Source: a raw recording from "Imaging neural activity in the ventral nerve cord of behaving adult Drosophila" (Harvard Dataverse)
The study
The authors open the dorsal thorax of adult flies to image nerve cord neurons by two-photon microscopy while the tethered fly moves its legs on an air-supported ball.

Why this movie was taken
It is one whole trial of many, collected to learn when Moonwalker Descending Neurons (MDNs) are active; earlier work showed that artificially activating them makes flies walk backwards. It was not picked for its content; there is no control group. Left: x-z cross-section of the neck connective in an MDN>GCaMP6s; tdTomato female. Cyan is GCaMP6s (calcium), red is tdTomato (activity-independent), white is both. Spots are cut axons, not individually identified; left/right is unrecorded. 0.145 µm/px horizontally; vertical is depth, scale unknown. Right: simultaneous infrared side view; yellow is a computed tint on pixels that moved; black means no video (covers 1.0-289.5 s). 300 frames, 0.968 s apart, 0-289.5 s; air puff at 24.9 s. Each neural frame averages 2 scans, smoothed, without motion correction; shifts or changes shared by both colours suggest tissue motion. One behaviour snapshot per frame cannot resolve steps or walking direction.

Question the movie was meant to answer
Does calcium in these axons change during the trial, and how does any change relate in time to the fly's movements or the puff?

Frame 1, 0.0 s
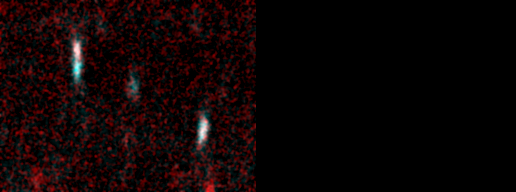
Moonwalker descending neurons carry commands from the brain to the leg circuits. From other work, there are two on each side of the brain, and their axons run through the neck connective into the nerve cord; forcing them to fire makes flies walk backwards. When such an axon spikes, voltage-gated channels admit calcium, GCaMP6s binds it and brightens, then fades over a second or more as calcium is cleared. This trial asks when that happens naturally in a fly free to move its legs on a ball and later hit by an air puff, which may act as an aversive or startling stimulus.

Here the connective shows two strongly labelled axon profiles and a fainter one between them, probably stretched in depth by the optics. The outer two carry both GCaMP6s and tdTomato, so GCaMP6s is detectable before the puff. One outer profile is richer in GCaMP6s at one end of its depth, which could mean two stacked axons with different calcium or expression, or a slight offset between channels. The deep patches with mainly tdTomato are not clearly axons. One frame cannot separate resting fluorescence from ongoing firing, and without video the fly's behaviour is unknown. This is only a starting reference: activity should raise GCaMP6s relative to tdTomato.

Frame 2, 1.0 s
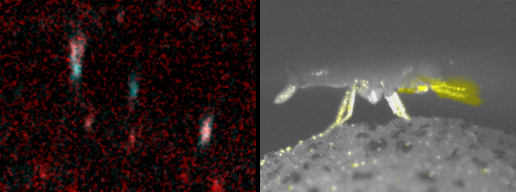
The fly is mostly standing, and MDN calcium is falling. GCaMP6s relative to tdTomato drops by about 30% in both outer axon profiles within one frame. That fits calcium being cleared after firing that ended before or near the start of the trial, though with only two frames scan noise or a shifted section could contribute: the profiles changed shape slightly and small tdTomato-rich patches appeared deeper. The faint middle one stays GCaMP6s-rich.

Several legs are planted on an almost still ball, while limbs at one end of the body sweep broadly in the air. The long limbless abdomen lies at the opposite end, so these are probably forelegs, waving or grooming rather than walking, although one snapshot cannot settle it. So vigorous limb movement need not come with rising MDN calcium. The GCaMP6s-rich deep end persists in one outer profile but not the other, making a uniform offset between channels less likely.

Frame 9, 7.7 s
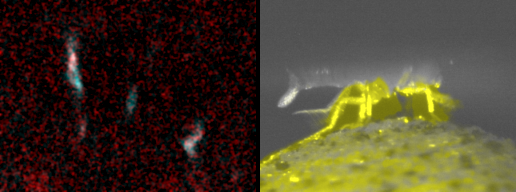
The two outer MDN axons first fall to rest, then switch on together about two seconds into a bout of leg movement. Until 4.8 s the fly stands on a still ball with one or two limbs sweeping, probably grooming, and GCaMP6s relative to tdTomato sinks in both axons to less than half its 1.0 s level. Spiking has probably stopped while calcium is pumped out. By 5.8 s many legs move and the ball turns, probably walking in an unresolved direction.

At 5.8 and 6.8 s the axons are still rich in tdTomato, so the bout begins without an obvious MDN burst. At 7.7 s the ratio roughly doubles in both; the middle profile does not follow. Spiking during the bout would explain this. It is only one frame, and the bent outer profile shows the connective moving, but bending alone would not raise GCaMP6s over tdTomato on both sides.

The deep end of one outer profile fades with the rest of that axon yet stays relatively richer in GCaMP6s than its upper part, so a standing difference in expression, or a second stacked axon, remains possible.

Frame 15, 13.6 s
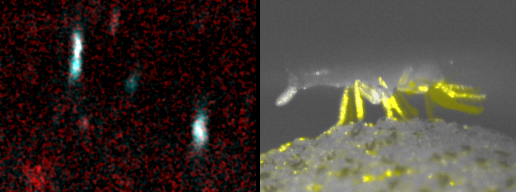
The MDN axons stay in a raised-calcium state through the walking bout. The GCaMP6s gain first seen at 7.7 s now persists in both outer profiles to 13.6 s, about four to five times the ratio they had at rest. One of them is bent at 9.7 s and its light is spread out, but its ratio holds. The faint middle profile does not join in. Sustained or repeated spiking on both sides would explain this, with slow GCaMP6s decay blurring separate bursts.

The legs keep cycling and the ball turns until 12.6 s. By 13.6 s the ball is nearly still and limbs are extended off one end of the body, yet the outer axons remain bright, from lingering calcium or continued firing. All this precedes the puff, so MDNs probably change activity around self-initiated movement.

The axons also brighten in the tdTomato channel while the deep tdTomato patches do not follow, so better alignment of the axons, or some GCaMP6s light leaking into that channel, may contribute. Neither would raise the ratio. One outer profile appears doubled at 10.7 s: two neighbouring axons, or one shifting between the averaged scans.

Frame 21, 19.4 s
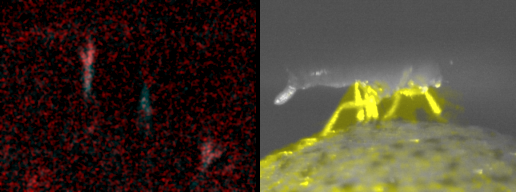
MDN calcium falls back once the walking bout ends. With the ball almost still and the other legs planted, both outer axons lose GCaMP6s from 14.5 to 17.4 s while tdTomato stays plainly visible, so this is unlikely to be just a dimmer view. One outer axon drops sooner; the other keeps GCaMP6s longest at its deep end. Decay over about 3-4 s suggests that spiking slowed or stopped and calcium was pumped out, favouring lingering calcium over sustained firing for the bright axons at 13.6 s. The middle profile stays GCaMP6s-rich without a clear parallel decline.

Meanwhile legs at one end of the body keep sweeping off the ball, probably grooming, so this movement does not require raised MDN calcium.

At 18.4 s many legs move and the ball turns again, but the outer axons remain GCaMP6s-poor through 19.4 s. As in the first bout, movement begins without an evident MDN rise. All profiles shift together at 19.4 s, so tissue motion could hide a small response.

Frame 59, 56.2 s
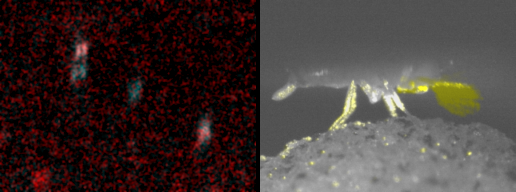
Both outer MDN axons switch on together at the time of the air puff, as the fly starts to move. At 22.3-23.2 s they are still near rest; the fly is almost motionless by 23.2 s. In the frame labelled 24.2 s the legs begin to move and GCaMP6s starts up, and by 25.2 s the ball turns strongly and the ratio is over twice its 23.2 s level. The puff at 24.9 s falls within or just after the 24.2 s frame, so it may have triggered both the movement and the firing. Frames almost a second long cannot show whether either began just before it, and comparably fast rises also occur without one, as at 7.7 s.

Calcium then stays raised with fluctuations while the fly keeps moving, dips around 43.6-45.5 s, and climbs to a second peak at 49.4-52.3 s, too late for the puff to be a direct cause. One outer axon forks at 50.3 s as the tissue moves. From 53.2 s the fly stands with limbs sweeping, probably grooming, and GCaMP6s falls by about half by 56.2 s, as expected if firing stopped and calcium was cleared.

The middle profile barely changes, which argues against a general brightness gain.

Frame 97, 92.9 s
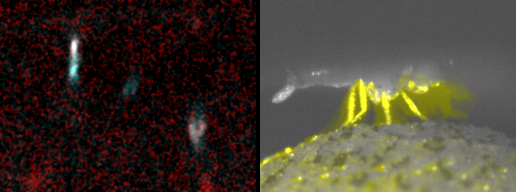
The MDNs stay mostly quiet through what looks like vigorous walking, then calcium drifts up in both outer axons. From 62.0 to 80.4 s many legs move and the ball turns in most frames, yet both axons remain tdTomato-rich. This strengthens the case that MDN calcium does not simply track leg movement. From about 81 to 85 s both gain GCaMP6s moderately, ending as the fly briefly stands with a limb off the ball at 85.2 s, and are low again by 86.1 s. They rise once more from 87.1 s and hold an intermediate level to 92.9 s, which weak or intermittent spiking would produce.

At 92.9 s one outer axon is distinctly the richer, especially deep, while its partner holds the level it already had. This one-frame difference lies near the limit of the usual scatter between them. In other work, one-sided MDN activation still drove backward walking but skewed it into a turn (PMC13001486); a turn is possible here but unresolved. The middle profile does not brighten, and the puff, 68 s earlier, is an unlikely direct trigger.

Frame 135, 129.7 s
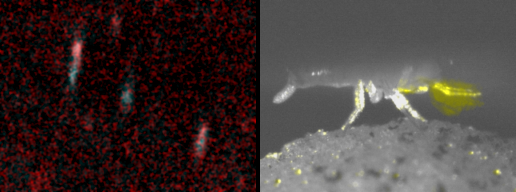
The two outer MDN axons are active together in two strong episodes separated by a quiet spell. GCaMP6s climbs in both from about 96 s and peaks at 100.7 s. The fly stops around 102-103 s and probably grooms until 109.4 s, while the ratio stays high for about two seconds, then falls in both, to less than a third of its value at the stop. Calcium lingering after walking, with perhaps some continued firing at first, fits this.

Both are tdTomato-rich at 111.3 s as many legs move again, climb to a second peak at 117.2 s, and are tdTomato-rich again by 123.9 s although leg and ball movement continue. Shared descending input, or the electrical coupling reported between MDNs (PMC13001486), could recruit both sides for a particular manoeuvre, but its direction is unresolved. A small rise on both sides at 127.8-128.7 s accompanies the end of walking, and by 129.7 s the fly stands, probably grooming, with falling MDN calcium.

At 117.2 s all three profiles split with similar spacing, so the connective moved between averaged scans. This favours motion over neighbouring axons for the earlier doubling, but would not itself make GCaMP6s exceed tdTomato.

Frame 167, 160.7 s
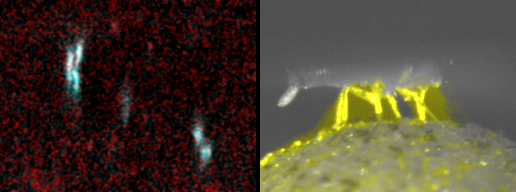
The two outer MDN axons fire together again, in two episodes with a trough between them. While the fly resumes walking they stay fairly low; a brief modest gain at 137.5 s fades, and by 140.4 s both are tdTomato-rich with the ball turning strongly. The ratio then doubles by 142-143 s while the ball is still turning, peaks around 145-148 s, and remains high as the ball slows and the fly stands at 146-147 s. Calcium therefore entered on both sides within about 2 s, during movement rather than at the stop.

GCaMP6s declines from 148 s and is lowest at 153.9-154.9 s although legs and ball are moving. It has recovered by 155.9 s and is high again at 160.7 s. Shared descending input or coupling between MDNs would explain the common timing; the kind of movement that goes with it is unresolved.

The profiles split at 153.9-156.9 s and at 160.7 s as the connective moves, which dims them, but the ratio is low in some split frames and high in others. The middle profile again shows no matching rise, and the puff is over 100 s past.

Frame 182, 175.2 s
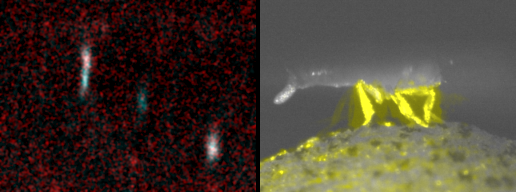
The two outer MDN axons stay in a high-calcium state until about 166.6 s, then settle at an intermediate level while the fly keeps moving. At 162.7 s both are bright and strongly GCaMP6s-rich with the ball turning strongly. Between 166.6 and 169.5 s the ratio falls by nearly half in both while tdTomato remains visible, so spiking probably slowed and calcium was partly cleared.

The axons do not return to rest: through 175.2 s, as many legs move and the ball turns, the ratio holds at roughly two to three times the level of their quiet spells. Weak or intermittent firing would maintain this. A leg reaches far out behind the body during the high state at 162.7 s but also at 173.3 s with lower calcium, so that posture is not a clear sign of MDN firing. At 168.5 s limbs briefly sweep off the ball at the other end.

The middle profile shows no parallel fall. All three profiles split at 170.4 s as the connective moves, but neighbouring unsplit frames give the same intermediate ratio.

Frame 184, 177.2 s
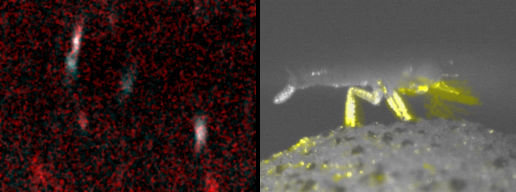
MDN calcium eases down from its intermediate level as the fly stops walking and probably starts grooming. At 175.2 and 176.2 s many legs move. By 177.2 s the ball is nearly still and the visible supporting legs look planted, while one or more limbs at one end of the body sweep off the ball, much like earlier stops.

Neither outer axon gains GCaMP6s. The ratio is about level in one and slightly lower in the other at 176.2 s, and by 177.2 s it has dropped about a fifth in both. One keeps its GCaMP6s-rich deep end as its upper part turns tdTomato-rich, probably through local expression, stacked axons or bending of the tissue. This stop therefore brings no MDN burst, though a response just beginning could still be hidden by GCaMP6s lag.

Only one outer profile splits at 176.2 s and it is single again a frame later, so motion partway through a scan is likelier than a second axon.

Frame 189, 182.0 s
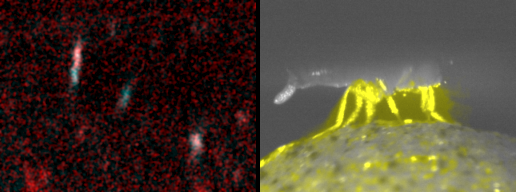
The fly goes from probable grooming back to what looks like walking without an evident MDN burst. At 178.2 s a limb is still off the ball, but other legs already move and the ball starts to turn; by 179.1 s the legs at that end are folding, and from 180.1 to 182.0 s many legs cycle over a strongly turning ball. Leg circuits, driven by other descending neurons or by activity within the cord, can probably start this bout without strong MDN drive, as at 5.8 and 18.4 s.

Both outer axons have slipped to a low ratio by 178.2 s and change little through 182.0 s. The response that GCaMP6s lag might have hidden at 177.2 s did not appear, so that stop brought no MDN burst. Small gains towards 182.0 s are within frame-to-frame variation. One axon's GCaMP6s-rich deep end weakens for a single frame at 179.1 s and returns, which could be tissue bending or noise.

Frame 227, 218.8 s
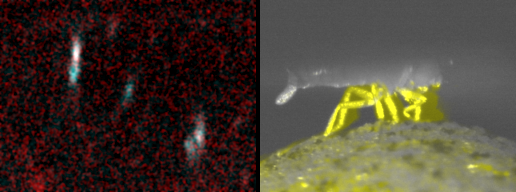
The two outer MDN axons sink to rest while the fly stands, fire together through one long episode, and begin another. At 187.8 s the ball is almost still and a limb sweeps off it; through about 192.6 s the fly stands, probably grooming, and GCaMP6s falls to one of its lowest levels. Many legs then move and the ball turns strongly, yet the axons stay low for several seconds, to 200.4 s. Both rise from 201.3 s, are GCaMP6s-rich at 206.2 s and peak at 209.1 s. The fly pauses at 210.0 s with limbs off the ball, and by 212-213 s the ratio has halved and stays low although walking has resumed. Both climb again at 217.8-218.8 s.

A shared descending input probably switches during movement, rather than with its start. At 218.8 s legs at one end are sharply folded beneath the body, perhaps in a different manoeuvre, but direction is unresolved.

The middle profile shows no matching episodes. One outer profile forks at both 206.2 and 213.0 s, so tissue motion probably contributes to the dimming but does not readily explain the opposite ratios.

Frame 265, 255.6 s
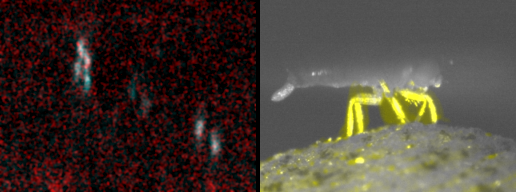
The episode under way at 218.8 s renews twice, then both outer MDN axons go quiet before calcium climbs again. GCaMP6s peaks at 224.6 s and again near 228-229 s, with a partial dip between while the fly stands briefly. The profiles are split by tissue motion at 224.6 s, but the middle one is dim, so this is not a general brightness gain. From 229.5 s the ratio falls steadily, through a pause near 234-235 s with limbs sweeping, to an almost pure tdTomato state at 234-238 s. Spiking has probably stopped and calcium has been cleared.

Walking resumes at 236-240 s with the axons still low, so other descending neurons or circuits in the cord probably sustain it, in an unresolved direction. Both axons then rise gradually and reach a moderate peak at 246-247 s as the fly comes to a stop. While it stands, probably grooming, to about 251 s, GCaMP6s eases down without a new burst. By 254.6-255.6 s many legs move again over a less strongly turning ball and both axons are clearly GCaMP6s-rich once more.

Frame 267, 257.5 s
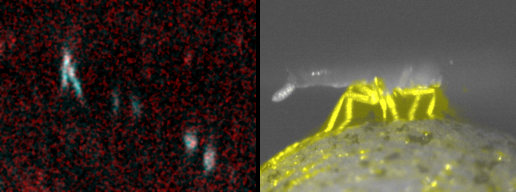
The two outer MDN axons hold the raised calcium they regained at 254.6-255.6 s as the fly goes from partial to fuller leg movement. GCaMP6s stays high relative to tdTomato at 256.6 and 257.5 s, so renewed firing is more likely than a noisy frame. One outer axon becomes somewhat GCaMP6s-richer, especially in its deeper part, while its partner holds level; a difference of this size is common between them and says little about a bias to one side. Continued or intermittent spiking would fit, as would bending that brings the GCaMP6s-rich deep end into view.

At 256.6 s a limb at one end sweeps while the legs at the other end remain on the ball; by 257.5 s nearly all visible legs are moving and the ball turns. Calcium was already raised before this fuller movement, but legs had also been moving, direction is unresolved, and the lead is too small to show that MDNs drove it. All three profiles are split at 257.5 s, so tissue motion limits any comparison of the two sides.

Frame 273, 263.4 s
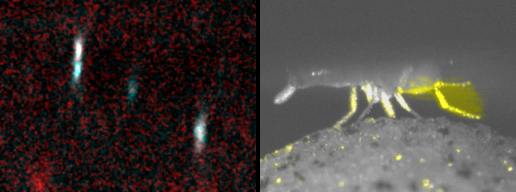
The two outer MDN axons stay in a raised-calcium state on both sides through a pause and a short bout of stronger movement. At 258.5 s the ball almost stops and most legs look planted, yet both axons remain GCaMP6s-rich, and both are at their highest at 260.5 s as many legs move. They stay high at 261.4 s, when the ball turns strongly.

Strong ball motion came with low calcium near 236-240 s but with high calcium here, so a particular manoeuvre, perhaps reversing, fits better than overall vigour; direction remains unresolved.

By 263.4 s the fly stands with a limb sweeping off the ball, probably grooming, while both axons keep appreciable GCaMP6s, most likely lingering calcium. The middle profile shows no matching rise. The axons are brighter in the tdTomato channel too, from better alignment or GCaMP6s light leaking into it, but that would not raise the ratio.

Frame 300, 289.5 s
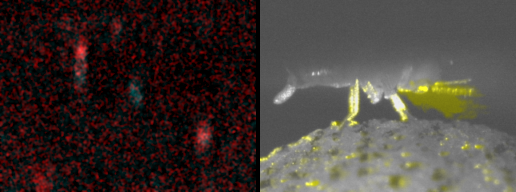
The two outer MDN axons go quiet, probably fire together once more near 280.8 s, and end the trial quiet as the fly stands. By 267.2 s both have lost most of the GCaMP6s seen at 263.4 s, supporting lingering calcium rather than continued firing at that stop. They stay tdTomato-rich to 276.9 s although many legs move, then both are GCaMP6s-rich from 280.8 to 282.7 s. The ball turns strongly at both 276.9 and 280.8 s, so MDNs probably switch with the kind of movement, perhaps reversing, rather than its vigour. Direction remains unresolved.

By 284.7 s the ball is nearly still and limbs sweep off it, probably grooming. GCaMP6s is reduced then and low by 289.5 s, while the sweeping continues, which fits calcium clearance after firing stopped.

The middle profile never joins clearly. Tissue motion splits some profiles, as at 276.9 s, and may add dimming, but does not readily explain the reversed ratio. Across the trial, episodes recur before and long after the puff, so it is not required; one rise coincided with it, and whether the puff caused that one remains open.

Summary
MDN axons carry brain commands through the neck connective to leg circuits. GCaMP6s gain relative to tdTomato reports calcium entry, probably from spiking, and lags it. The two outer axon profiles repeatedly switched between low and raised calcium almost in step (correlation 0.94, no lag at one-second resolution), as shared descending input or the electrical coupling reported between MDNs (PMC13001486) would produce. The ratio was high at about 8-16, 25-55, 96-107, 114-119, 143-152, 156-168, 202-211, 218-231, 245-249, 254-265 and 280-284 s, with weaker gains near 81-85 and 88-95 s. Some of these are probably several bursts; frames of about a second cannot separate them.

The axons were quiet during much leg movement, including 18.4-22, most of 62-80 and 236-240 s, so other neurons probably sustain that walking. When the fly stood, probably grooming, calcium fell in nearly every frame and never rose sharply, typically halving in about 2-3 s, as clearance after firing would produce. The fainter middle profile showed no matching episodes. Tissue motion split and dimmed profiles, but does not readily explain the repeated reversals in ratio.

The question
Largely yes for calcium, only partly for movement. Calcium very probably changes: the outer axons are GCaMP6s-rich at 162.7 and 224.6 s but tdTomato-rich at 4.8 and 289.5 s. The larger rises began while the legs were moving or starting to move, often seconds after the ball began to turn, and outlasted some stops. Yet many legs move at 19.4, 160.7 and 224.6 s alike, so movement is not sufficient, and the ratio is only weakly related to how much the ball moves. Activity tied to a particular manoeuvre, perhaps reversing, is plausible, but the direction of walking is unresolved, so neither that link nor causation is shown.

The puff at 24.9 s coincided, within one frame, with the start of movement in an almost motionless fly and with one of the fastest calcium rises of the trial. It may have triggered both, but similar rises occurred without it here and in another trial of this fly with no puff, so one puff cannot settle it. One trial cannot establish a rule.

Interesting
The middle profile stays comparatively GCaMP6s-rich without joining the outer episodes, and looks the same in another trial of this fly. It could be an off-target neuron, or an MDN with weak expression or different activity. I am fairly sure of the mismatch, unsure of identity. Tracing the axon to its cell body, or labelling single MDNs, would test this.

One outer profile has a deep end richer in GCaMP6s than its upper part in almost every frame, at rest and when active, and it looks the same in the other trial, whereas its partner has no such gradient. Two stacked axons with different expression or resting calcium could explain it. I am sure of the gradient, unsure of the cause. Finer depth imaging with motion correction and sparse labelling would separate these.

The fly often began walking with the MDNs quiet, and calcium rose only later, as at 7.7 and 201.3 s; near 25 s, by contrast, calcium and movement began together around the puff. MDNs could be recruited late in spontaneous bouts for a change of direction but early when the fly is startled. I am moderately sure of the delays, much less of the contrast, which rests on one puff. Repeated puffs with fast imaging and ball-rotation tracking, then silencing MDNs, could test it.

